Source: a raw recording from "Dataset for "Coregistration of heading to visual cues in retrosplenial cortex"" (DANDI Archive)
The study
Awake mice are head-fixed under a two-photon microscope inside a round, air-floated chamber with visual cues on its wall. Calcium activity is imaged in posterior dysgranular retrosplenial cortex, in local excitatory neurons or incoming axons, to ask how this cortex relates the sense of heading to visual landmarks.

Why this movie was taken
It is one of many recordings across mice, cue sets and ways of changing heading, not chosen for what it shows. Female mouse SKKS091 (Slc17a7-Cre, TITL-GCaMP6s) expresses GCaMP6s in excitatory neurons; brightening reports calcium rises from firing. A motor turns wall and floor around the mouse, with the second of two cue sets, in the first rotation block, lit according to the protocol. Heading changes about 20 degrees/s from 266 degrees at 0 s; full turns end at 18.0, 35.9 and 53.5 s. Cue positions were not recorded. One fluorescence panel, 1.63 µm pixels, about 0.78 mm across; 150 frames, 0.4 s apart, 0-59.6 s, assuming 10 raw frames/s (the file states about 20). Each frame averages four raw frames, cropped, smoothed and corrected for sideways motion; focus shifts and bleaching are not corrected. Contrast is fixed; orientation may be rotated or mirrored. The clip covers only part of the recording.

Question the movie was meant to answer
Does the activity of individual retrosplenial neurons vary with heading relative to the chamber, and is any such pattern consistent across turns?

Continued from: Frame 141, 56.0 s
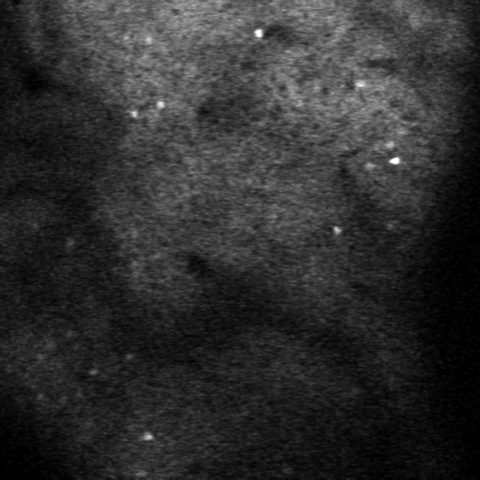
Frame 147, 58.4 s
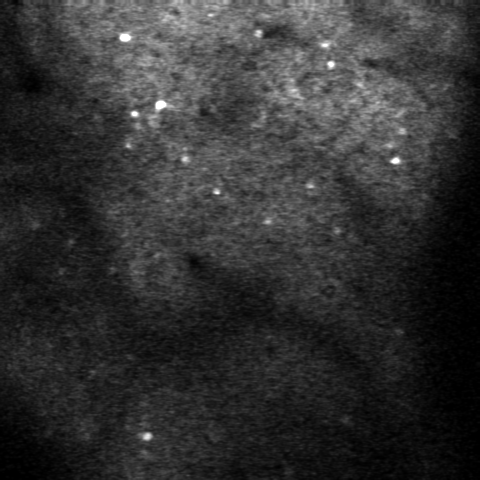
Retrosplenial neurons become active in two phases as heading moves from about 316 to 4 degrees, the second in a step that coincides with tissue motion. At 56.4-57.2 s (about 327 to 343 degrees), a pair just above the saturated right-hand neuron brightens, as it did at 38.0-38.8 s near 314-329 degrees, and a cell right of centre that was lit near these headings in all three turns reappears faintly by 57.6 s. Two cells beside the central dark patch light up by 57.2 s. These changes precede the motion, so they support a drive linked to heading or to a cue seen from it.

An upper-left neuron appears at 56.8 s and climbs to saturation by 58.0 s, as expected if repeated spikes add calcium. The two cells beside the patch are nearly lost between 57.6 and 58.0 s, quickly enough for loss of focus to contribute. In that step another left-hand neuron saturates, cells emerge nearer the centre and in the upper right, the padded top edge returns and the tissue texture changes. A similar joint brightening accompanied padding at 27.6 s, near 98 degrees, so movement, with arousal or a focus shift, explains both steps better than heading.

The neuron beside the upper dark spot weakens from 57.6 s, when focus is changing, so this says little about heading. The bottom and right-hand neurons stay bright.

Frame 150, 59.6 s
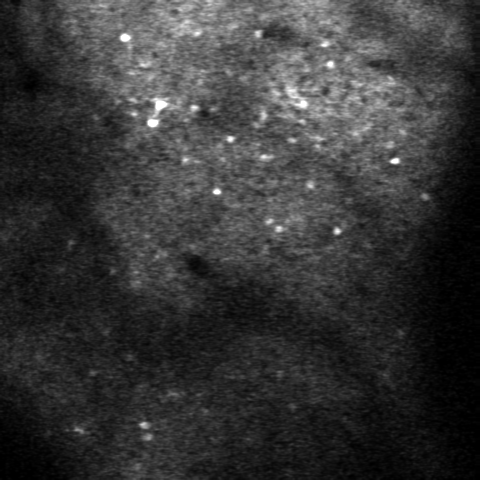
Retrosplenial tissue probably shifts in depth again as heading moves from about 4 to 28 degrees, while neurons are recruited with the movement. At the left, a second neuron goes from unseen to saturated by 58.8 s, about 30 µm below the one already saturated, and a process, probably a dendrite, appears between them. Over the next step or so the bottom neuron dims as another emerges just above it, a swap that depth alone could produce, so its earlier rises and falls may not all be firing.

Several central cells emerge by 59.2 s and strengthen by 59.6 s, and one at lower right of centre climbs over three steps, which suits accumulating calcium. The neuropil brightens as well. The bright set and the tissue texture now resemble those at 29.6-30.4 s, when the chamber stood near 140-156 degrees and the tissue had just moved. The same cells therefore follow movement at very different headings, so motion, with arousal or a returning plane, fits better than heading.

Over three turns, activity clearly varies, and a few cells return near 320-350 degrees on each pass, but no neuron shows clean, narrow tuning in every turn; corrected traces over more turns are needed.

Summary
In retrosplenial cortex, moving visual cues, and perhaps the floor underfoot, can reach excitatory neurons while head fixation leaves the vestibular organs without rotation. Firing admits calcium, which GCaMP6s reports as a quick rise and slower decay. At any moment, only a few dozen or fewer neurons stood out from the neuropil.

During the first turn, neurons rose and fell at different times, and twice the whole neuropil dimmed or brightened by about 8% with them (6.0 and 16.0 s), which suggests shared input. Activity kept shifting through the second turn. From 27.6 to 29.2 s the tissue moved through the imaging plane; about twice the usual number of cells then stayed bright once it settled, and faded over 2-3 s, so movement probably brought both a depth shift and a burst of activity. The plane stayed slightly displaced until about 50 s and then drifted back. Slower handovers filled that period, activity was sparse near 50-53 s, and motion-linked recruitment returned at 58-59.6 s. A large right-hand neuron and an upper-left neuron stayed visible in most frames, though the right-hand one weakened at 28.8 s.

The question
The movie answers this partly. Activity clearly varies with time, and some of it repeats with heading. The overall pattern of active cells was more alike about one turn (17.6-18.0 s) and two turns (35.6-36.0 s) apart than at nearby delays, though the likeness was weak. Sixteen cell-and-heading matches held on at least three passes, against about three (at most nine) when the turns were shifted at random. Half of them lay between 320 and 360 degrees: one upper-right cell brightened there in all three turns, one right of centre did so strongly or weakly, and a pair beside the right-hand neuron did so near 38 and 57 s. Another upper-right cell switched on near 260-280 degrees on three of four passes. A cue in view, arousal at one part of the turn, or true heading tuning would all fit.

Most other cells were inconsistent. The first-turn burst at 7.2 s did not repeat in the second turn, the bottom neuron was active over most headings, and the neuron left of the lower dark spot repeated near 85-150 degrees in turns one and three but differed in turn two. The neuron beside the upper dark spot followed the changes in tissue depth, so its fades are probably not heading signals. In freely moving mice only about 12% of retrosplenial units were classed as head-direction cells (PMC10932540), so few clear candidates are expected. Three turns, saturation and the displaced plane leave single-cell tuning unproven.

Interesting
1. Sixteen of the 21 spots bright at 59.6 s were also bright at 30.0 s, headings about 120 degrees apart, each time just after tissue motion. This could be an ensemble recruited by movement or arousal, or a plane returning. I am confident of the recurrence, not its cause. Volumetric imaging with a calcium-independent marker, plus pupil and locomotion records, would separate these.

2. The right-hand and upper-left neurons are bright across most headings. They may fire persistently, or have strong sensor expression or poor calcium control. The persistence is clear; the cause is unknown. Unsaturated imaging in darkness and at rest, with targeted electrical recording, would test it.

3. Neurons 15-30 µm apart sometimes change oppositely (7.2 and 17.2 s) while the tissue texture is steady, suggesting that neighbours receive different inputs. I am fairly sure of these two cases; similar swaps near 30 and 59 s could be depth. Motion-stable recordings could compare signal correlation with distance.

